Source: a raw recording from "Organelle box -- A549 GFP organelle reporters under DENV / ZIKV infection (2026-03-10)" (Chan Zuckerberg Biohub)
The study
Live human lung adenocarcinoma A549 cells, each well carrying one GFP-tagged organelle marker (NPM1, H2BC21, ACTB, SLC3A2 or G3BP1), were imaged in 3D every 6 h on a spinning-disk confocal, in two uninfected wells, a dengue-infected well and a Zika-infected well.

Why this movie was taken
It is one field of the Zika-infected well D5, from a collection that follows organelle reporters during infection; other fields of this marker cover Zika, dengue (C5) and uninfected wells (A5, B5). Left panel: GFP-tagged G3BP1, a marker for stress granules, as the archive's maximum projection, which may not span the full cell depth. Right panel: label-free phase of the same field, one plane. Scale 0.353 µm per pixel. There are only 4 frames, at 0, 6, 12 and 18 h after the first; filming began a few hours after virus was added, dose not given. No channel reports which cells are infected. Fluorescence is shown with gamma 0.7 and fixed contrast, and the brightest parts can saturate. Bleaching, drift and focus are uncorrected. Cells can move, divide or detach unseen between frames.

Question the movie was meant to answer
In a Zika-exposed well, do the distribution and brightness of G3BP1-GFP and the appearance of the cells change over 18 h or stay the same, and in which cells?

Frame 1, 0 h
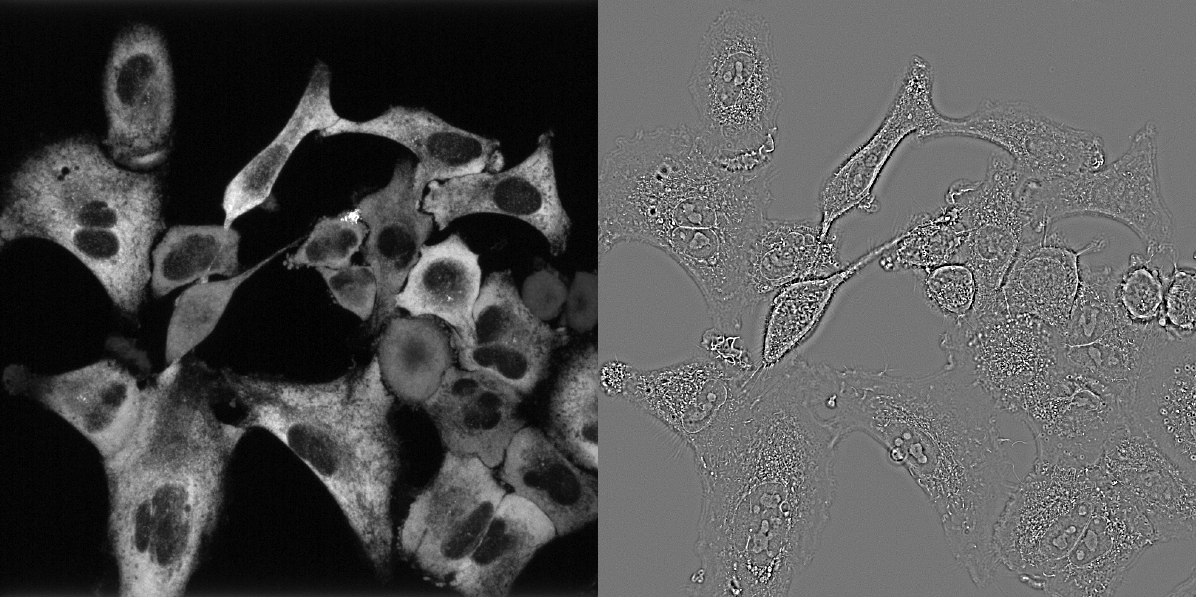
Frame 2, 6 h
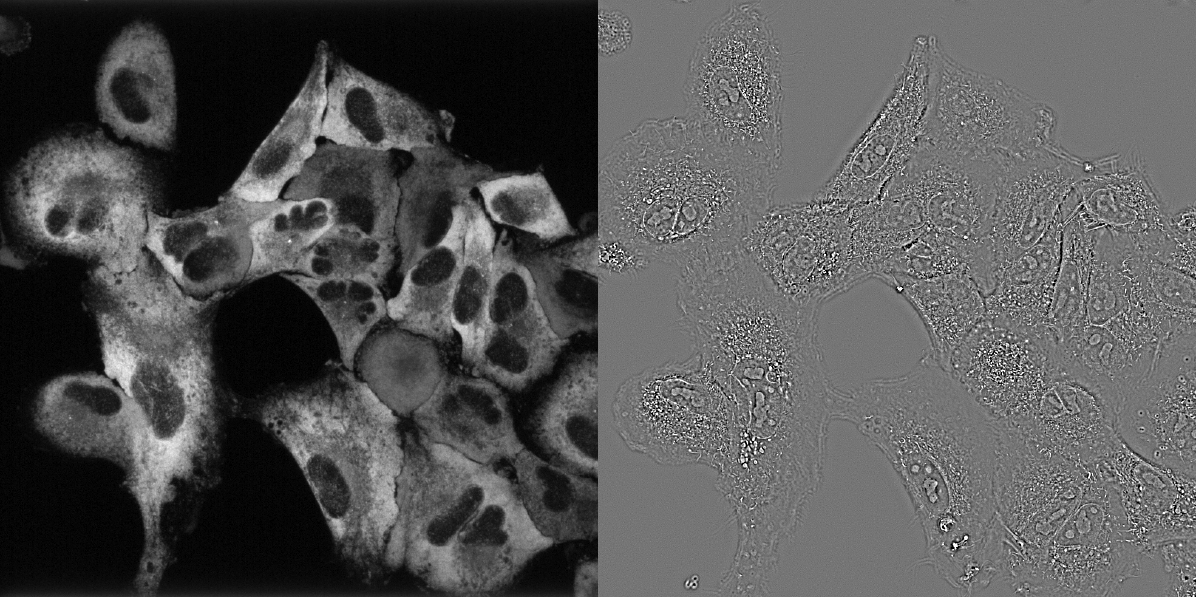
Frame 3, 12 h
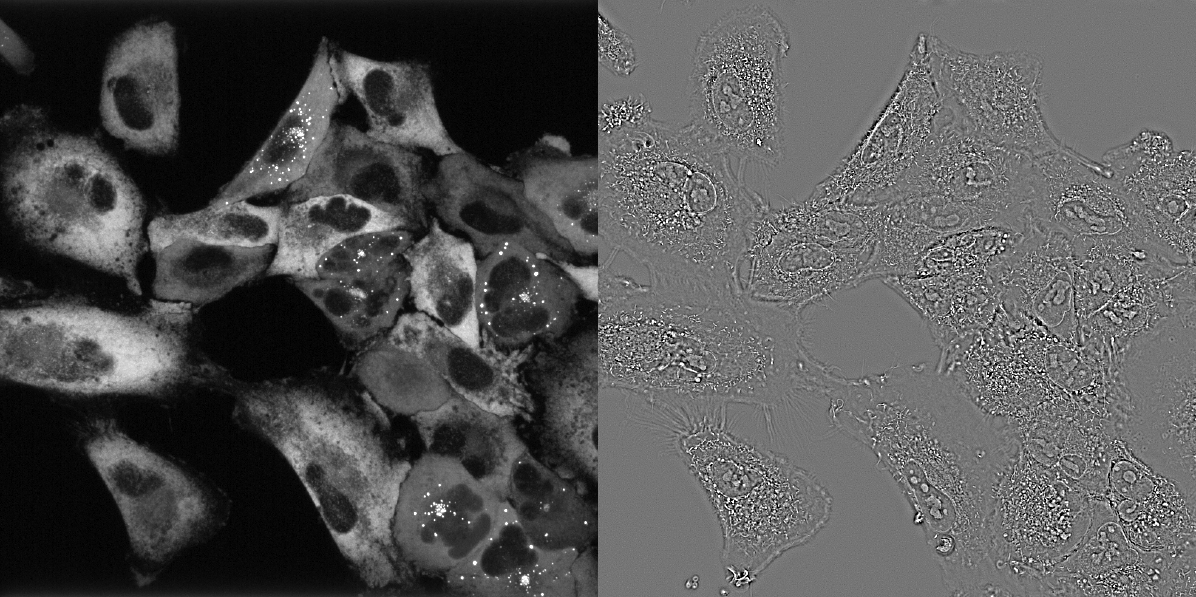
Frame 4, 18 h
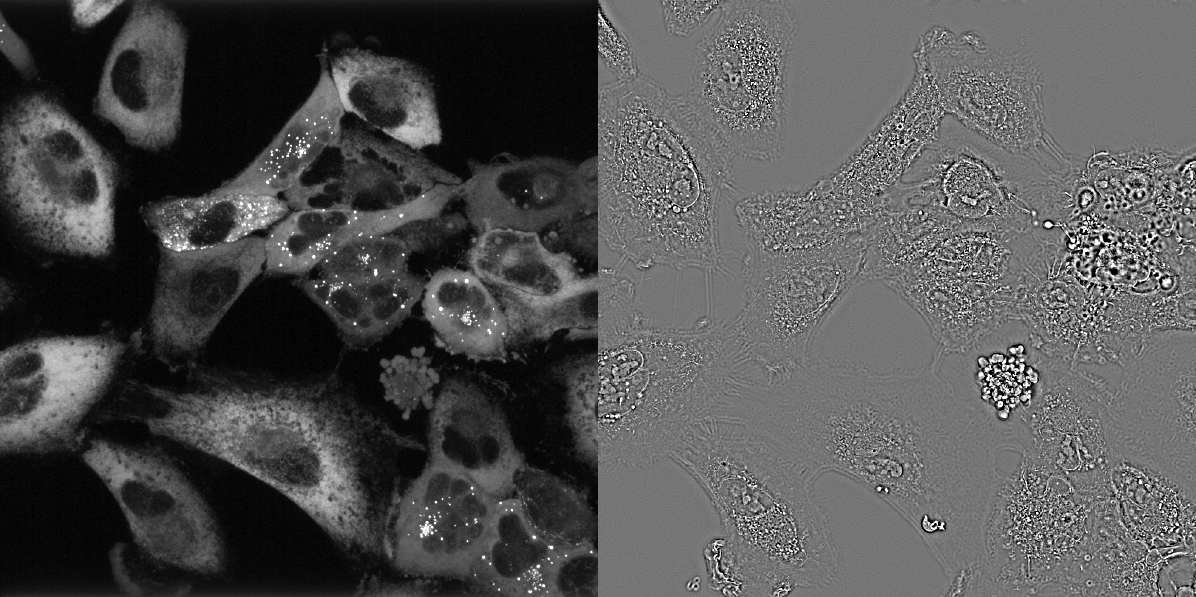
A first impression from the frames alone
G3BP1 condensation starts in a few cells by 12 h and then appears in adjoining cells by 18 h, while the large spread cells stay dispersed. Seen: almost no foci at 6 h. At 12 h a subset of cells holds many foci with sharp limits at cell borders. At 18 h the two clearest new responders directly touch cells that already had foci. The large cells across the gap and the upper isolated cell never respond. Known: double-stranded RNA can trigger G3BP1 condensates through PKR, or RNase L bodies. Inference: responders may be infected cells reaching a threshold at different times, with contact spread or shared susceptibility giving the local clustering. The opposite reading is also possible: smooth cells could be infected cells in which Zika holds granule assembly down. Adjacency is weak evidence, because most cells in the sheet touch a responder, and one touching dim cell stays smooth.

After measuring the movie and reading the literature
Stress-granule dots appear cell by cell during infection
In three Zika-exposed fields of one well, about a quarter to a third of cells show bright dots of a stress-granule protein by 12 to 18 hours of filming while two uninfected fields show no rise, but most smooth cells touching a dotted cell (13 of 20) stayed smooth, so passing from cell to cell is not shown.

The tests that the causal claims need could not be run: no marker of infection, p-eIF2α or RNase L activity, one well per virus, and frames 6 h apart.

What is seen. G3BP1, normally spread through the cytoplasm, gathers into foci cell by cell. High-contrast foci number 17, 15, 134 and 169 at 0, 6, 12 and 18 h, against 7 to 25 throughout two uninfected fields. By hand, 20 of 77 cells in three Zika fields carry foci at 12 h and 27 of 83 at 18 h; in one dengue field 6 of 37 and 14 of 40. In the main movie the elongated cell goes from 2 to 36 foci between 6 and 12 h, and the left bright neighbour from 0 to 34 between 12 and 18 h, while the named large and isolated cells stay smooth. The first reader's account of this movie holds.

What does not generalise. One very large cell in ZIKV_12 is full of foci, so spread cells are not exempt. Foci also go: two ZIKV_2 cells lose them between 6 and 12 h, so 'new' at 18 h may not be first.

Neighbours. In the main movie 2 of 6 followed cells touching a 12 h responder converted, against 0 of 6 not touching (p=0.45). Three Zika fields together give 7/20 against 1/32 (p=0.0035), falling to p=0.07-0.085 among cells with at least two contacts; dengue gives 4/9 against 6/16, no effect. Responders are not clustered at 12 h, and the 18 h excess (28 contacts v 16.7) loses significance on contact matching (p=0.24). Two doubtful labels would weaken the pooled result. Thirteen of 20 touching cells stayed smooth, so contact is not sufficient. Maximum projection can make overlap look like contact and bias these counts; it does not easily explain the difference from uninfected fields.

Explanation, inferred. An asynchronous, largely cell-autonomous response to viral double-stranded RNA is simplest, at about 0.75. Shared exposure, sister cells, sheet density or local spread could each add clustering and cannot be told apart. Stress granules and RNase L bodies are both open.

In print. The nearest paper opened reports stress granules in 10% of Zika-infected A549 cells at 24 h, nearly all with phosphorylated eIF2α; that phosphorylation is PKR-dependent and late. Since most infected cells there lacked granules, smooth cells here may be infected. Paracrine granules are known for a calicivirus. The record reports no result. What is left as new is a coarse live view of a known heterogeneity and an unproven hint of local clustering.

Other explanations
1. Local spread (virus passing to neighbours, or a paracrine signal). For: Zika pooled 7/20 v 1/32; paracrine granules exist for feline calicivirus. Against: 13 of 20 touching cells stayed smooth; main movie alone p=0.45; no effect in dengue (4/9 v 6/16); weaker with at least two contacts (p=0.07-0.085) and after contact matching at 18 h (p=0.24 all, 0.066 Zika). About 0.1 as the driver.
2. Sister cells or shared exposure giving local clusters. For: adjoining pairs respond together in ZIKV_2. Untested: lineage is not visible at 6 h spacing. Compatible with the main explanation; about 0.4 as the source of any clustering.
3. Smooth cells are infected cells in which Zika suppresses granules. For: Zika limits granules in print (abstracts), and 90% of infected A549 cells in a check lacked them, so some smooth cells probably are infected (about 0.6). Against the stronger form, that responders are uninfected: foci rise only in virus-exposed fields, but bystander responders would also do that, so this is weak evidence (about 0.1).
4. Imaging artefact or reporter overexpression. Two uninfected fields with the same settings show no rise. Below 0.03.
5. A well or medium effect other than virus. One well per virus; cannot be excluded; about 0.07.

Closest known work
Nearest: PMC10830107 (opened by passages). A549, G3BP1 by immunofluorescence, fixed: 10% of Zika-infected cells contain stress granules at 24 h, nearly all p-eIF2α positive. Same virus, cell line, protein and minority response. Differs: fixed, cells not followed, no neighbour analysis in the passages read. It also says wild-type A549 cells form only RNase L bodies in response to dsRNA. LEFT AS NEW: only the live 6-hourly view and an unproven hint of clustering.
PMC7008361 (opened by passages): RNase L bodies, small round foci; live A549 imaging after poly(I:C), 87% of wild-type cells, mean 261 min. Trigger is transfected dsRNA, not virus, in that assay.
PMC10653888 (opened by passages): A549, Zika and dengue-4, PKR-dependent late p-eIF2α; no granule imaging in the passages read.
PMC8976915 (opened by passages): paracrine granules in bystander cells, feline calicivirus; precedent for spread in another virus.
PMC13497286 (opened by passages): live G3BP1-GFP every 10 min in SFV and MHV infection; reports average counts and dissolution of granules.
PMC8177694 (opened by passages): RNase L response heterogeneous between cells.
PMC6613768 (passages; abstract), PMC5531678 and PMC11236161 (not opened; openings): Zika limits stress granules.

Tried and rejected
- Clustering by join count: none at 12 h; 18 h excess (p=0.007) lost on contact matching (p=0.24). Power is low, so this does not exclude clustering.
- Contact v conversion: main movie never significant (p=0.45, 0.23); pooled Zika significant, dengue not.
- Labels that could weaken the pooled result: one ZIKV_12 converter on the left edge is scored as touching by the watershed, while by eye it mainly abuts a smooth cell; one ZIKV_2 cell scored as a non-touching non-converter regains faint foci at 18 h. Recoding was not run; both would move the result towards no effect.
- Dilute-GFP loss as a responder mark: also in a non-responder.
- The loosest foci threshold does not separate conditions (main 419, 376, 409, 381); the conclusion rests on the strict one plus viewing.
- A round bright cell at right of the main movie at 18 h may be an old or a new responder; not counted as a converter.
- Projection: the archive's maximum projection can put overlapping cells' foci in one outline, miss foci outside its depth and make overlap look like contact. It could bias the adjacency counts, but not easily the infected-v-uninfected rise. Saturation affects brightness, not the presence of foci. Four frames at 6 h can hide transient foci, so 'new' at 18 h may not be first.
- ZIKV_11, DENV_1 and two controls not opened (limit).

